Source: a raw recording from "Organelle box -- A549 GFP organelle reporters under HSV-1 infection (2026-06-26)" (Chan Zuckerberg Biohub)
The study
Live A549 human lung adenocarcinoma cells, each well carrying one GFP-tagged organelle marker, are left uninfected or given mCherry-tagged herpes simplex virus 1 (HSV-1) at MOI 3 and imaged by spinning-disk confocal every 3 h.

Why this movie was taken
It is one of 32 infected fields (wells B3, C3) with this marker; 9 uninfected fields (well A3) are the control. It was not chosen for what it shows. Fields of one well may overlap and are not independent replicates. Four panels show one field: top left, GFP-tagged SLC3A2 (plasma membrane marker), a maximum projection that may not span the cells' whole depth; top right, label-free phase reconstructed from brightfield, one plane; bottom left, the virus's mCherry, which fills infected cells, one plane; bottom right, Hoechst (DNA), one plane. Seven frames, at 0, 3, 6, 9, 12, 15 and 18 h after virus was added; 0.352 µm per pixel. Cells can move, divide or detach unseen between frames. Fluorescence has gamma 0.7 and fixed contrast, and the brightest parts can saturate; bleaching, drift and focus are uncorrected.

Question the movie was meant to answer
What, if anything, happens to the plasma membrane marker, cell shape, DNA stain and viral mCherry signal over 18 h after virus is added, and when?

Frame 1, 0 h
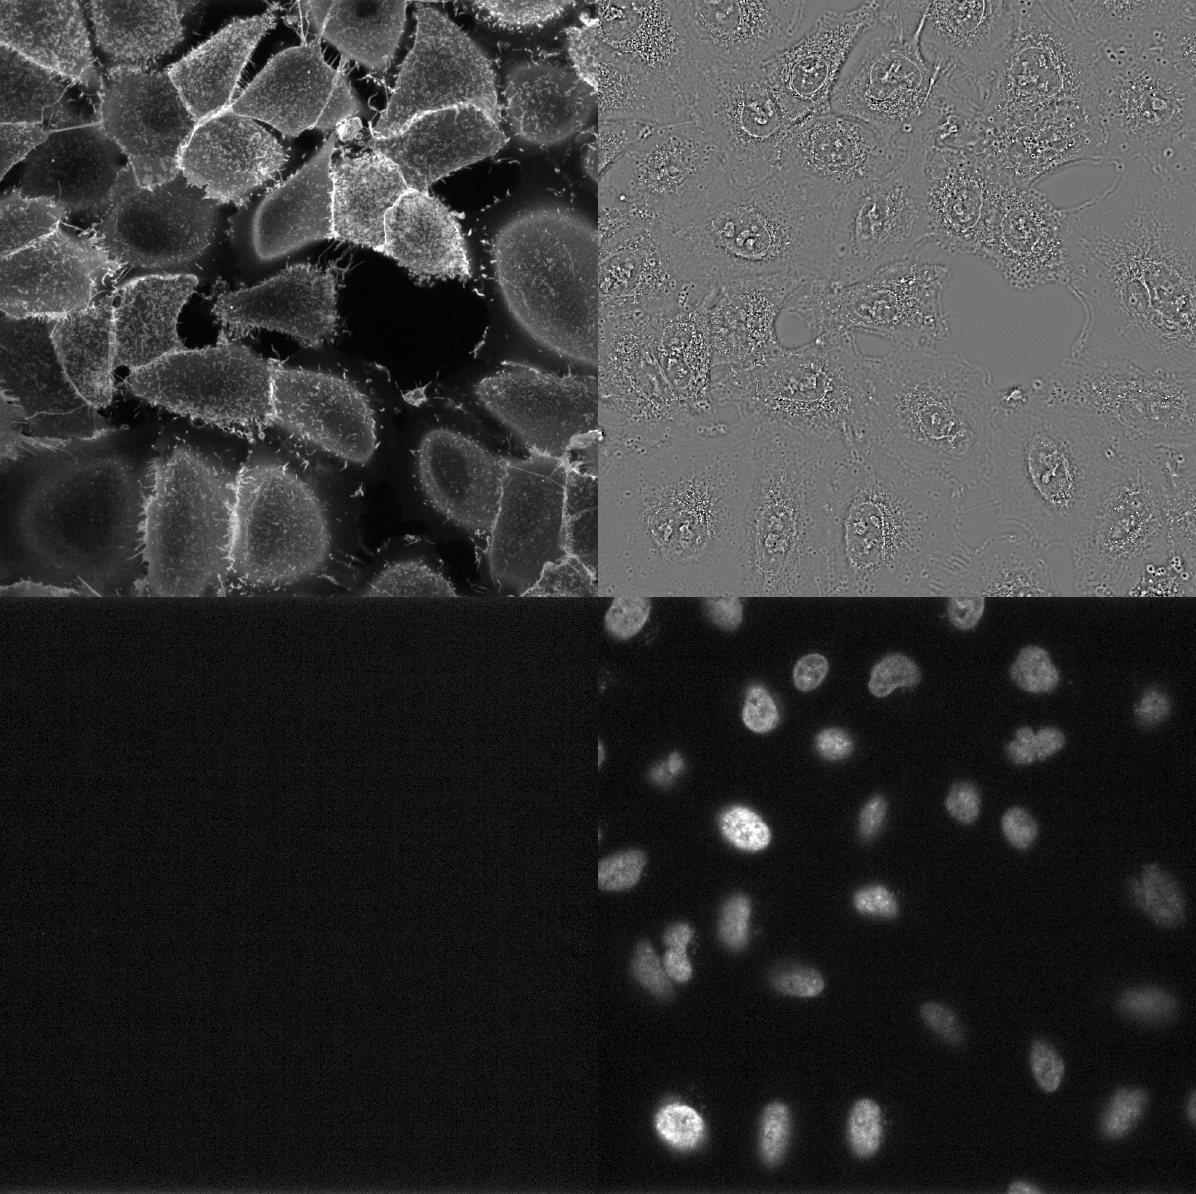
These are A549 cells, a lung epithelial cancer line, growing as a flat, nearly continuous sheet. Their plasma membrane is marked by SLC3A2 (CD98 heavy chain), a glycoprotein known to escort amino acid transporters such as LAT1 to the surface and to support integrin signalling. The marker outlines cell borders, where two neighbouring membranes meet edge-on, and picks out short protrusions, probably microvilli across the upper surface, with finer spikes and retraction fibres at free edges. Its level varies from cell to cell, which may reflect expression or cell height.

HSV-1 has just been added. In other work, its envelope fuses with a cell membrane, the capsid travels to the nucleus, and viral genes take over transcription, replicate DNA there and remodel chromatin, cytoskeleton and membranes. The experiment asks when those steps become visible. At MOI 3, about 95% of cells would be expected to receive infectious virus if it were evenly distributed.

For now the cells look uninfected: they are well spread around a few open gaps, their nuclei are mostly smooth ovals with a few lobed ones, and phase shows prominent nucleoli and granular cytoplasm around them. No mCherry is detectable, as expected before viral gene expression; this cannot tell us which cells have already bound virus.

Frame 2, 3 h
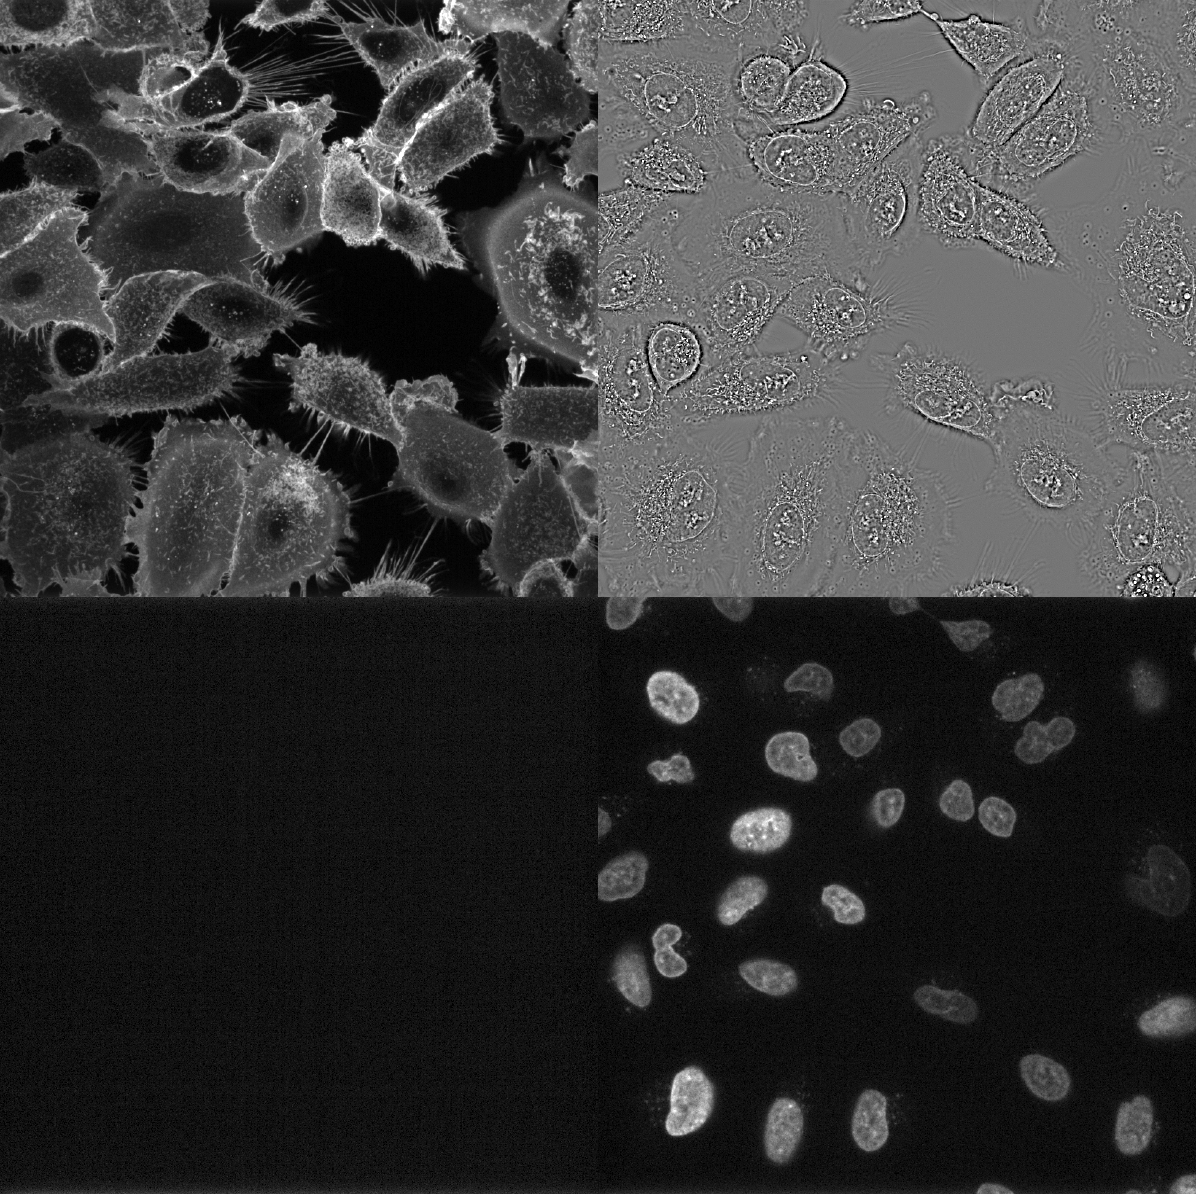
The cells are pulling in from their thin outer margins and from one another before any viral mCherry is detectable. In phase, smooth cell-free gaps have widened, and SLC3A2 outlines narrower cells with many straight spikes; the area it covers falls from about 86% to 80% of the field. The longest spikes bridge gaps and are probably retraction fibres, membrane tethers left at old adhesions. A few cells have rounded up with steep edges, while others remain broad. The number of nuclei is similar, so contraction explains the gaps better than cell loss.

Uninfected cells in well A3 do not retract over these hours; they hold or gain area. Retraction therefore goes with infection, and reporter protein needs time to accumulate and mature, so early infection is the likeliest cause. Something else in the virus inoculum remains possible.

The large cell near the gap now shows clustered SLC3A2 around its nucleus, either surface folds or internalised membrane. DNA texture is crisper and already weighted further toward the nuclear edge than in uninfected cells, but contraction and focus can shift the plane, so I would not call chromatin remodelling yet.

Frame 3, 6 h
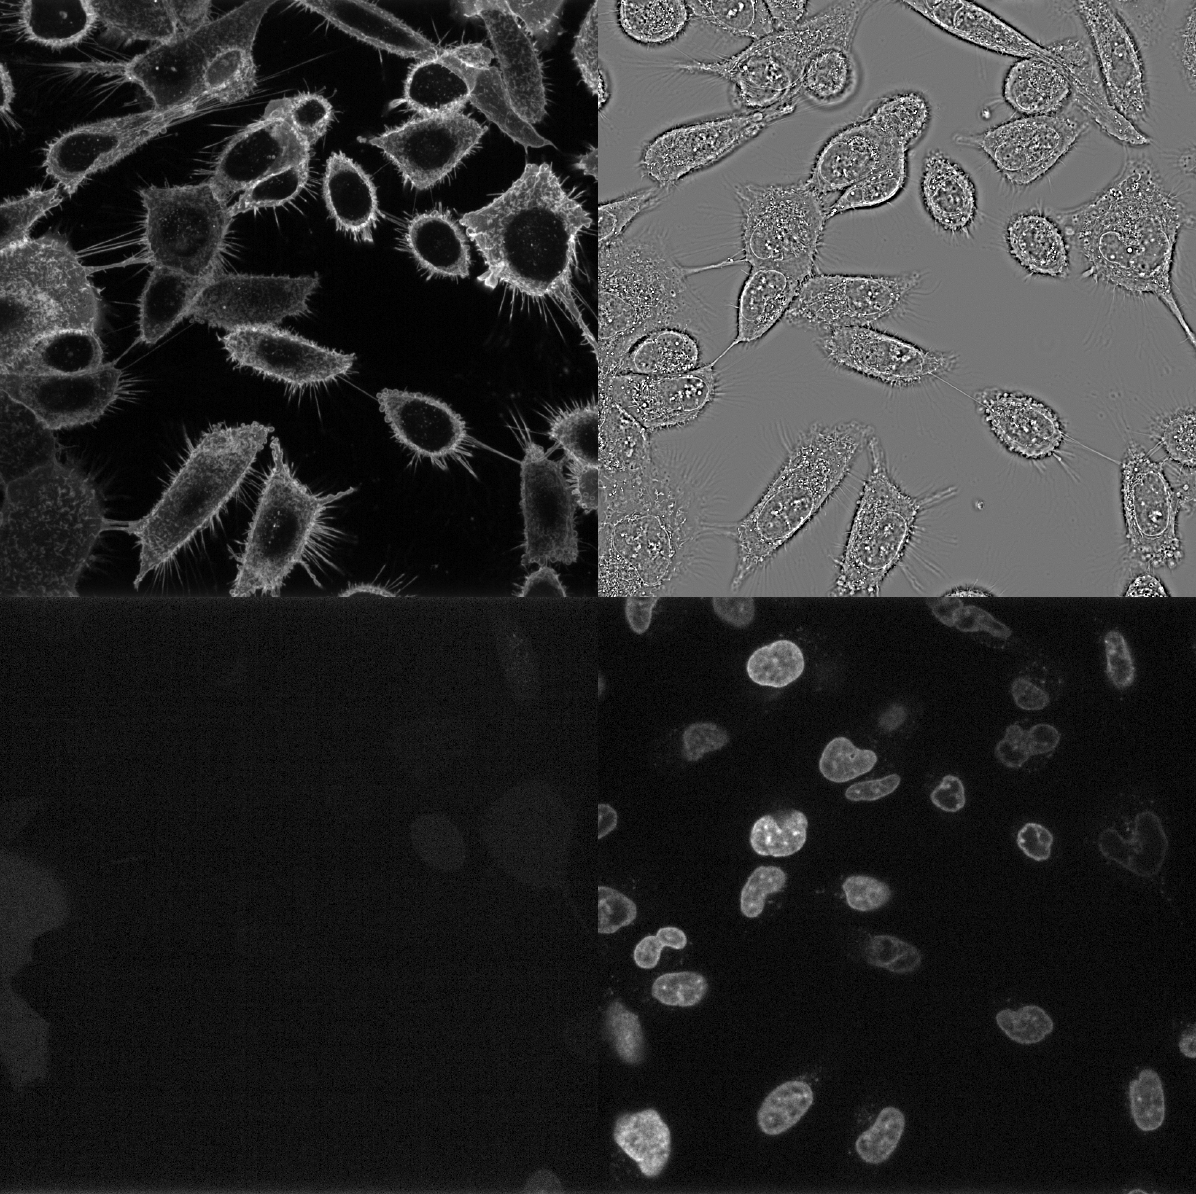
The infection becomes visible now: faint mCherry fills about a third of the cells, so viral gene expression has produced enough reporter to detect. Signal differs between cells, as expected if they received different virus doses or started expression at different times, and one spindle-shaped cell already carries faint puncta.

Contraction has gone much further: SLC3A2 now covers less than half the field. Most cells are separate, narrow spindles or ovals, still tethered by retraction fibres and bristling with spikes, with similar numbers of nuclei. Uninfected fields gained cover by this time, so a handling shock does not explain it. Yet many contracted cells lack detectable mCherry, while the positive cells at the left edge remain broad, so reporter level does not predict shape. Dark centres in the SLC3A2 projection probably mean that taller cells' upper membranes lie outside it, not that marker was lost.

Several nuclei now have DNA concentrated at the rim around a darker interior. They include a small rounded cell and its large neighbour, both faintly mCherry-positive, and an oval cell whose mCherry is barely above background. This fits host chromatin being pushed aside by growing viral replication compartments, although those are not labelled here, and suggests that nuclear change can precede detectable reporter. Many other nuclei keep DNA throughout.

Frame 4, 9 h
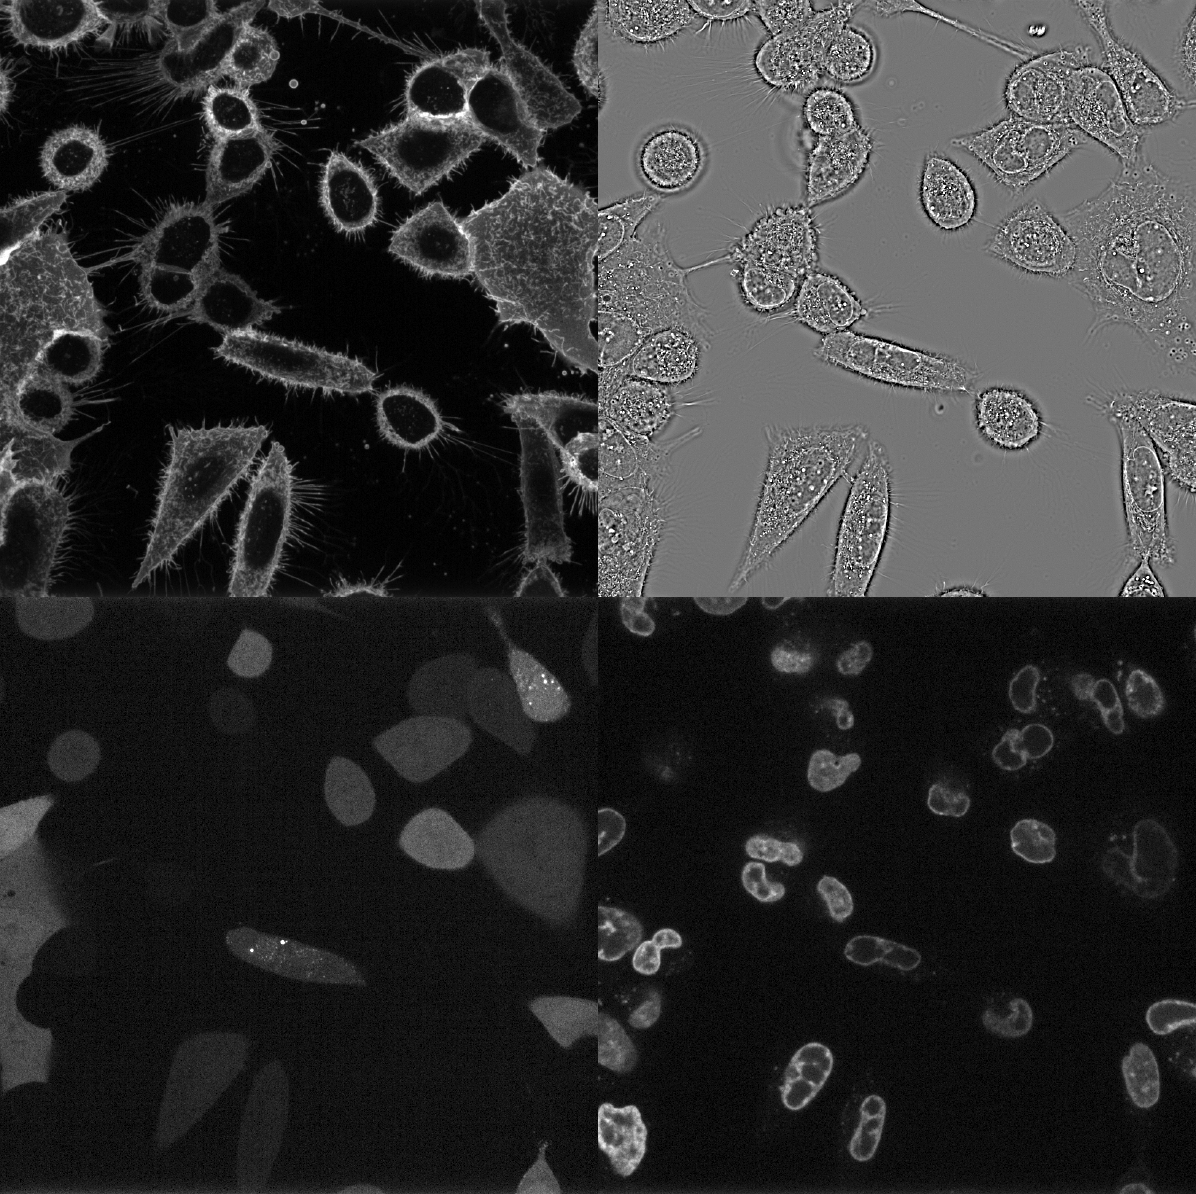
Infection has passed from onset to strong viral gene expression. mCherry now fills most cells, still at very uneven levels, so many cells that contracted without reporter at 6 h were probably already infected. Two cells also carry bright mCherry puncta, perhaps reporter aggregated or trapped in lysosomes.

The nuclei change with it: many now show DNA at the rim and in thin septa between rounded dark areas, clearest in the two long cells at the lower edge. Expanding and merging viral replication compartments would push host chromatin aside this way. Similar DNA displacement in the rounded cell beside the elongated punctate one, with almost no mCherry, suggests that reporter can lag behind nuclear change.

Shape change is not one-way. Several cells round further, but the large cell at right and its small neighbour, both mCherry-positive, have re-spread. The large cell now shows SLC3A2-rich microvilli or folds across its former dark centre, supporting the view that tall cells escaped the projection rather than lost marker.

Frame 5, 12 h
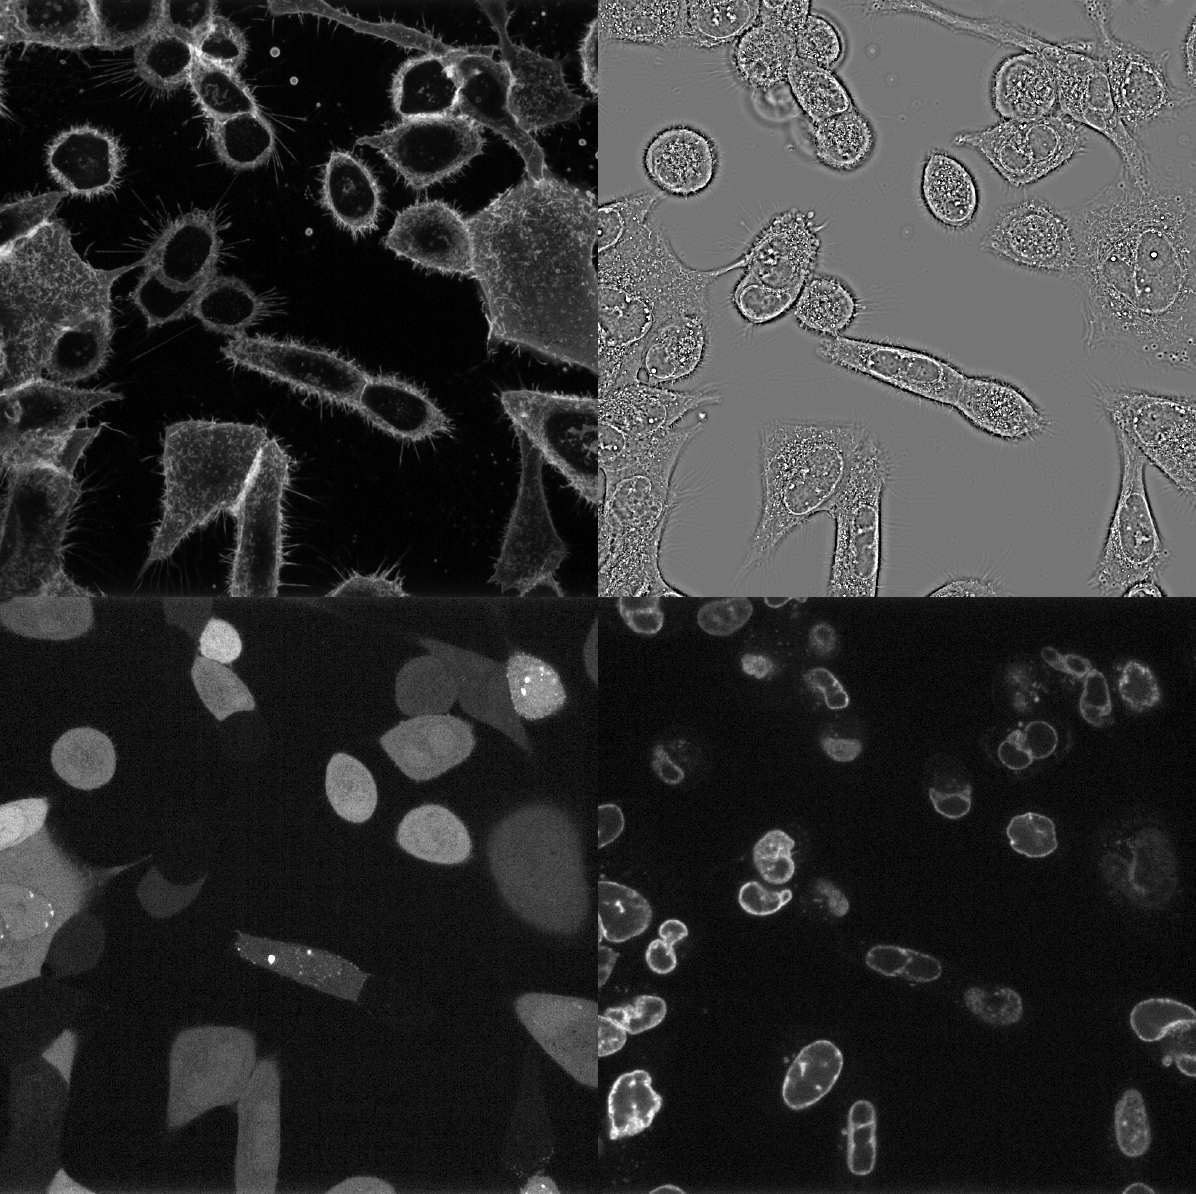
Viral gene expression keeps rising while the nuclei reorganise further. mCherry has brightened in most positive cells, including the isolated round and oval ones, where it has more than doubled on the display scale, but unevenly. The largest puncta in the elongated cell have grown, as if some merged, though small ones remain, and new ones ring the nucleus of the broad cell at the left edge; reporter clumps or lysosomal trapping could produce either pattern.

In the broader of the two lower cells, the DNA septa have largely gone, leaving a rim around one enlarged nuclear interior, as expected if replication compartments merged. Its slender neighbour keeps a septum. The nearly mCherry-free cell has a patchy nucleus with a dark area, less clearly displaced than at 9 h, and a different focal plane could account for that.

Despite strong infection, the broad lower cell and several at the left edge have re-spread. Others have made contact: the lower pair now share an SLC3A2-bright border, and the elongated cell meets its round neighbour. SLC3A2 still marks borders and spikes, so advancing infection has not abolished adhesion or surface marker. Small vesicle-like SLC3A2 bodies also show inside the dark centres of the isolated oval cell and a cell of the upper cluster, so some marker lies below the surface.

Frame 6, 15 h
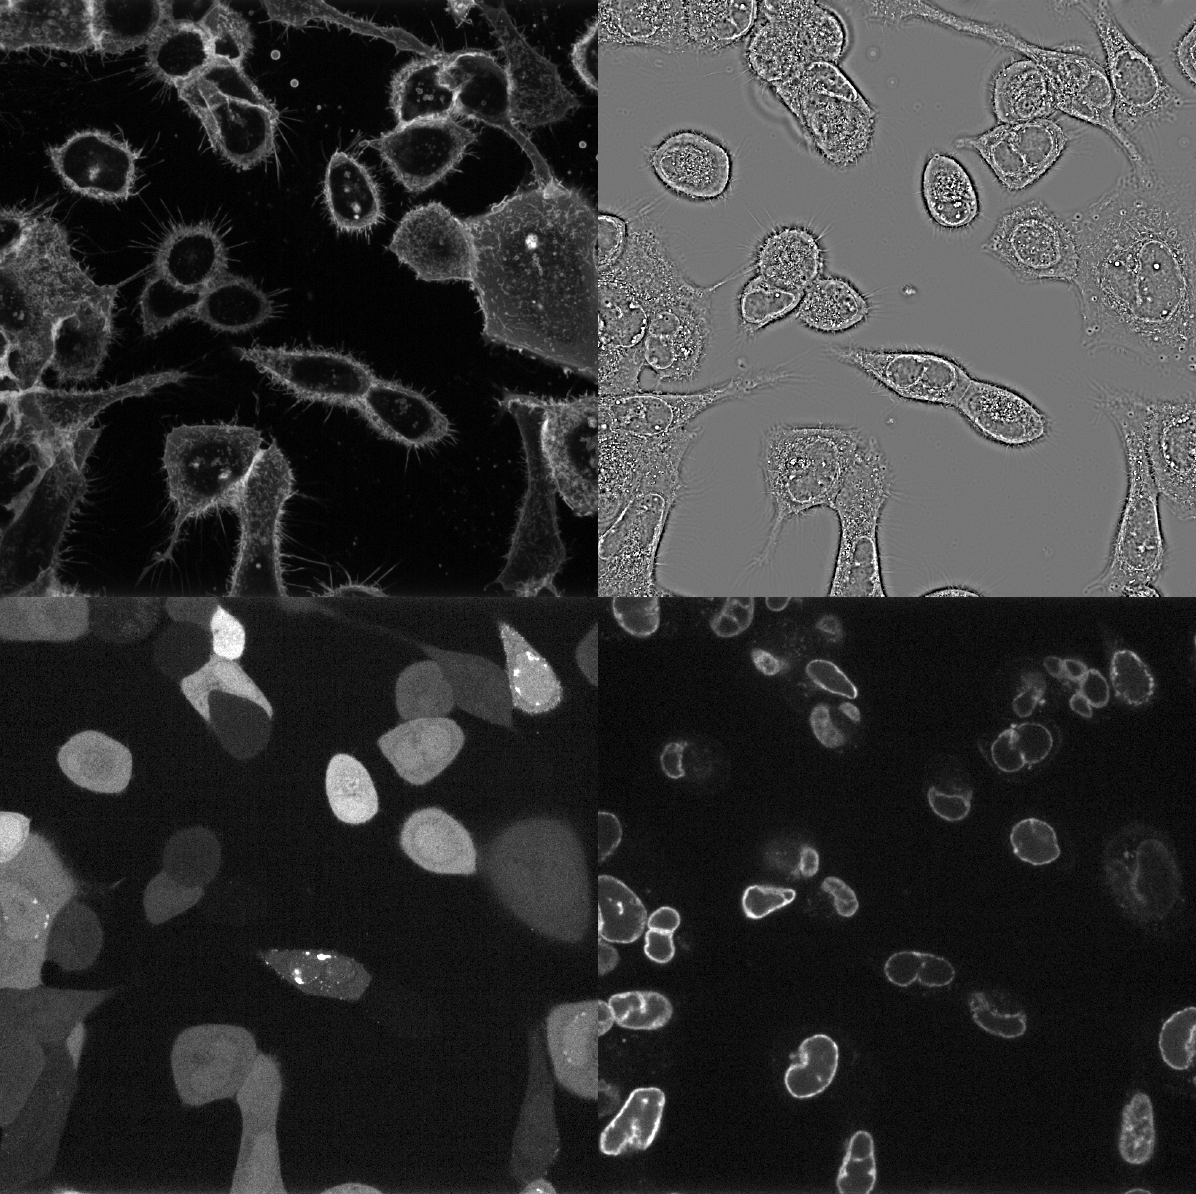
SLC3A2 is now concentrated in bright bodies inside several infected cells. They have grown in the isolated oval cell and newly appear in the rounded cell at upper left and over the nuclear region of the broad lower cell and the large flat cell. In the oval and rounded cells they sit within dark centres, where the projection shows no upper membrane, so they are probably internal. HSV-1 uses recycling endocytic membranes for its envelope (PMC8262985), so internalised or retained marker is plausible. In the flatter cells surface folds remain possible, and a few flat uninfected cells carry dimmer clusters too. SLC3A2 still outlines borders and spikes, so the surface is not emptied, though it is dimmer than early on.

Viral expression keeps rising in the isolated oval cell and the upper cluster, where a bright cell now curves around a dim neighbour that has become clearly detectable. The upper cell of the trio also turns positive, through slow expression or later infection. The large flat cell and the broad lower cell have levelled off.

The broad lower cell's nucleus has become kidney-shaped as its margin draws back to a thin tail. The almost mCherry-free partner of the punctate cell now has DNA displaced into a curved band, so nuclear change again runs ahead of its reporter, though focal plane remains a caveat.

